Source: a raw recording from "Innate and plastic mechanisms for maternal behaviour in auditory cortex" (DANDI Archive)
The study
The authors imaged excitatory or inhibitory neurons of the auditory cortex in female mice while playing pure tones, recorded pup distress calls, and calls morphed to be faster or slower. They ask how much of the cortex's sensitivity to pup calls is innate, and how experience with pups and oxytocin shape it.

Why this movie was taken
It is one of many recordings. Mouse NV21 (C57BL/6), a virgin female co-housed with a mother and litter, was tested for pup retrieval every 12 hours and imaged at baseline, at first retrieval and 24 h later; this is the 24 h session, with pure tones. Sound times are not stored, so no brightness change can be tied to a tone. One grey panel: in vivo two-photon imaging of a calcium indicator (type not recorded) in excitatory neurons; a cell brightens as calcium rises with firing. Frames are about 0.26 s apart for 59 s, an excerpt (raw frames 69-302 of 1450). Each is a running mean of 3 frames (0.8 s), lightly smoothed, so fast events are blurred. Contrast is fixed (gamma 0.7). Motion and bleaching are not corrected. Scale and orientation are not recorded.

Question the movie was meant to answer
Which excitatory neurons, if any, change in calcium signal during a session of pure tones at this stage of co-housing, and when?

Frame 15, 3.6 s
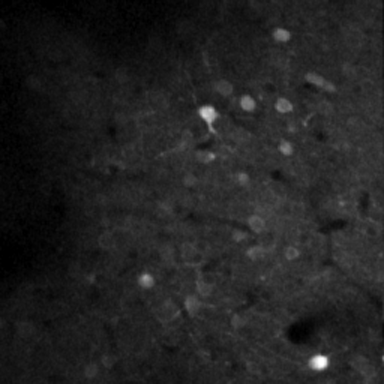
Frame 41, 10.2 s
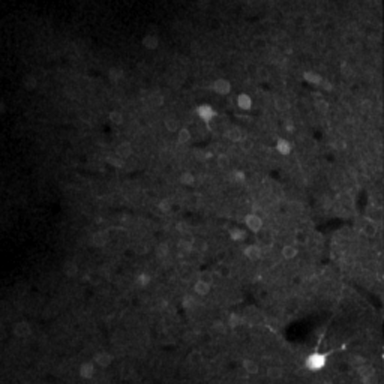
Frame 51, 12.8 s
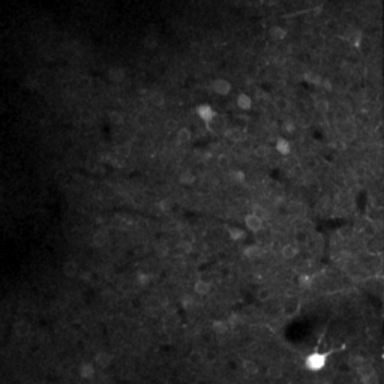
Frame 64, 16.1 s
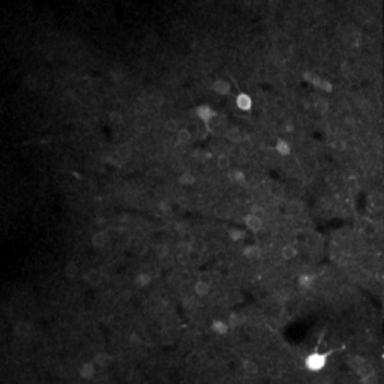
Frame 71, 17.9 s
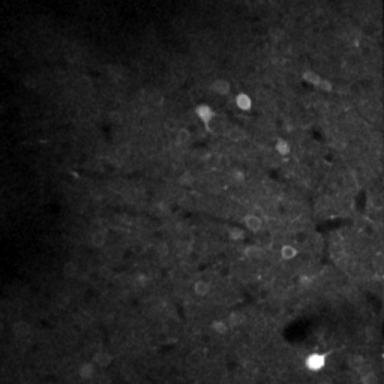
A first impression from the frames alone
A small group of separated neurons appears to fire together repeatedly, with different members missing each time. The thick-process neuron and the same upper-edge soma are bright together at 3.3 s, in the large surge at 23.3 s, and again at 48.9 s. The small ring neuron is raised at 2.8 s and slightly at 48.9 s, yet it fires strongly near 18 s without a strong burst in the other two. The upper-edge soma is also active near 13 s. The intervals between the three joint events are close to multiples of 20 frames. Repeated co-activation could mean shared tuning (the same tone returning), a recurrently connected ensemble, or common arousal input. The 3 s event has movement, but the 49 s event is in still tissue. Three coincidences are few.

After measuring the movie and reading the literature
Cells brightening together mostly follow a five-second beat
Two separated auditory-cortex neurons brighten together three times, with a third clearly joining once, and these moments fall on a five-second beat seen across the field, so ordinary responses to repeated tones are likelier than a special linked group, although tone times were not stored.

The tests that would settle this cannot be run: tone times and identities are not stored, and only 232 of 1450 frames are available.

What is seen is narrower than the finding. The thick-process neuron and upper-edge soma rise together on 3 of 12 beats, strongly on two (frames 10 and 190). The ring neuron clearly joins once, and faintly at 190; at 90 its signal is not soma-shaped. At 23.3 s the thick cell's rise is moderate, begins a frame early, and resembles its off-beat rises. Tissue is still at the second and third events.

The near-regular spacing the reader noticed extends beyond these cells. Of 225 onsets at 153 spots, 72 fall in two-frame windows every 20 frames (5.12 s). The phase was chosen from these data; against the best of any phase, with surges kept together, p=0.0017. It weakens to 0.02 without the large surge, 0.006 without the trio, and 0.07 without both. The edge soma has 4 of 4 onsets on the beat and the ring 2 of 2, but the thick cell only 1 of 2, and just 9 of 28 ROIs have any. Dark tissue also brightened on several beats; the rise nearly vanishes with falling baseline, so it is not an additive light leak. A three-frame mean cannot create a 20-frame period.

The beat starts at raw frame 80 here. A multiples-of-20 rule, fixed beforehand, succeeded in one of three other tone movies (NV43, 22 of 85 onsets, p=0.0015) and failed in NV32 and EV30, where weaker clustering sits at other phases. Neither pup-call movie shows it.

I infer, at about 75%, that the beat is the tone train and the coincidences are overlapping sound responses that vary by presentation. Cells answer different subsets of beats, and four of 12 beats bring few onsets. Tuning itself is untested, and a test for one returning tone at 10 and 190 was inconclusive.

The linked-group reading is not shown. Thick-edge rise correlation (0.45) does exceed 10 of 10 whole-beat shifts and survives regression on other cells, but two strong events carry it, and shared tuning would do the same. Thick-ring correlation is near zero.

The nearest paper I opened, PMC12685297, states that repeated tones recruit differing, intermingled co-tuned ensembles in auditory cortex. Nothing established here goes beyond that. The source paper could not be opened. Score low: real coincidences of two cells, probably sound-driven, with a coupled pair left as an untested possibility.

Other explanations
1. Recurrently linked pair beyond shared tuning (about 10%). FOR: thick-edge rise correlation 0.45 exceeds 10 of 10 whole-beat shifts (maximum 0.38) and is 0.46 after regressing out other ROIs and beat. AGAINST: two strong events carry it, and a returning tone gives the same; thick-ring r=0.08 (5 of 10 shifts equal or exceed it); edge-ring 0.43 falls to 0.29.
2. Arousal or movement as common input (about 7%). FOR: movement in the first event, and the thick cell rises with movement after 216; field-wide rises of 17-28% at 50, 70 and 90. AGAINST: beat timing; still tissue at 90 and 190; only 4% field rise at 190. No arousal measure exists.
3. Chance (about 8%), above all for the thick cell at 90. Thick-edge slot permutation p=0.015, uncorrected.
4. Artefact as cause of the beat: not supported. A dark area and a vessel also rise on several beats, which is a warning; but across baseline octiles the rise shrinks nearly to zero in dark tissue (frame 90: 29.5 to 1.3 x10^-3), so it is not an additive light leak. Out-of-focus neuropil is likely there. A global gain change does not fit cells that stay flat or fall on the same beats.

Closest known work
PMC12685297 (Kang, Babola, Kanold 2025; opened, passages read): nearest opened paper. It states, with earlier citations, that repeats of the same tone activate differing ensembles in auditory cortex and that co-tuned cells are spatially intermingled. Same: separated cells respond together with varying members. Differs: known tones, many repeats, holographic stimulation. Left as new here: nothing established; only an untested possibility of one coupled pair.
PMC7269667 (not opened; abstract): local heterogeneity of frequency preference.
PMC10956720 (not opened; abstract): trial-by-trial variability of 2-photon sensory responses.
PMC11097631 (not opened; abstract): ensemble activity in auditory cortex, Fragile X mice and controls.
PMC8387235 (opened): co-housing study with photometry and single units; no tone ensembles in the passages read.

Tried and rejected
- Motion as the source of the three events: rejected.
- Ring as a member at 23.3 s: neuropil-like.
- Reliable three-cell group: thick-ring correlation near zero.
- Same tone at 10 and 190: similarity 0.50 fell to 0.31 without the trio's surroundings, below several other pairs; not established.
- Fixed raw-frame phase in all tone movies: failed in 2 of 3.
- Original claim that many cells follow the beat: narrowed; 9 of 28 ROIs have any on-beat onset.
- Independent-shift null: too lenient, since surges link spots; replaced by block jitter with the best phase.
- Additive light leak: checked because a dark area rose on beats; rejected.
- Averaging and excerpting: a 3-frame running mean blurs onset times by about a frame and widens the window but has no 20-frame period; neither it nor the choice of excerpt can make cells fire together. The 59 s excerpt can make three coincidences look more typical than they are.

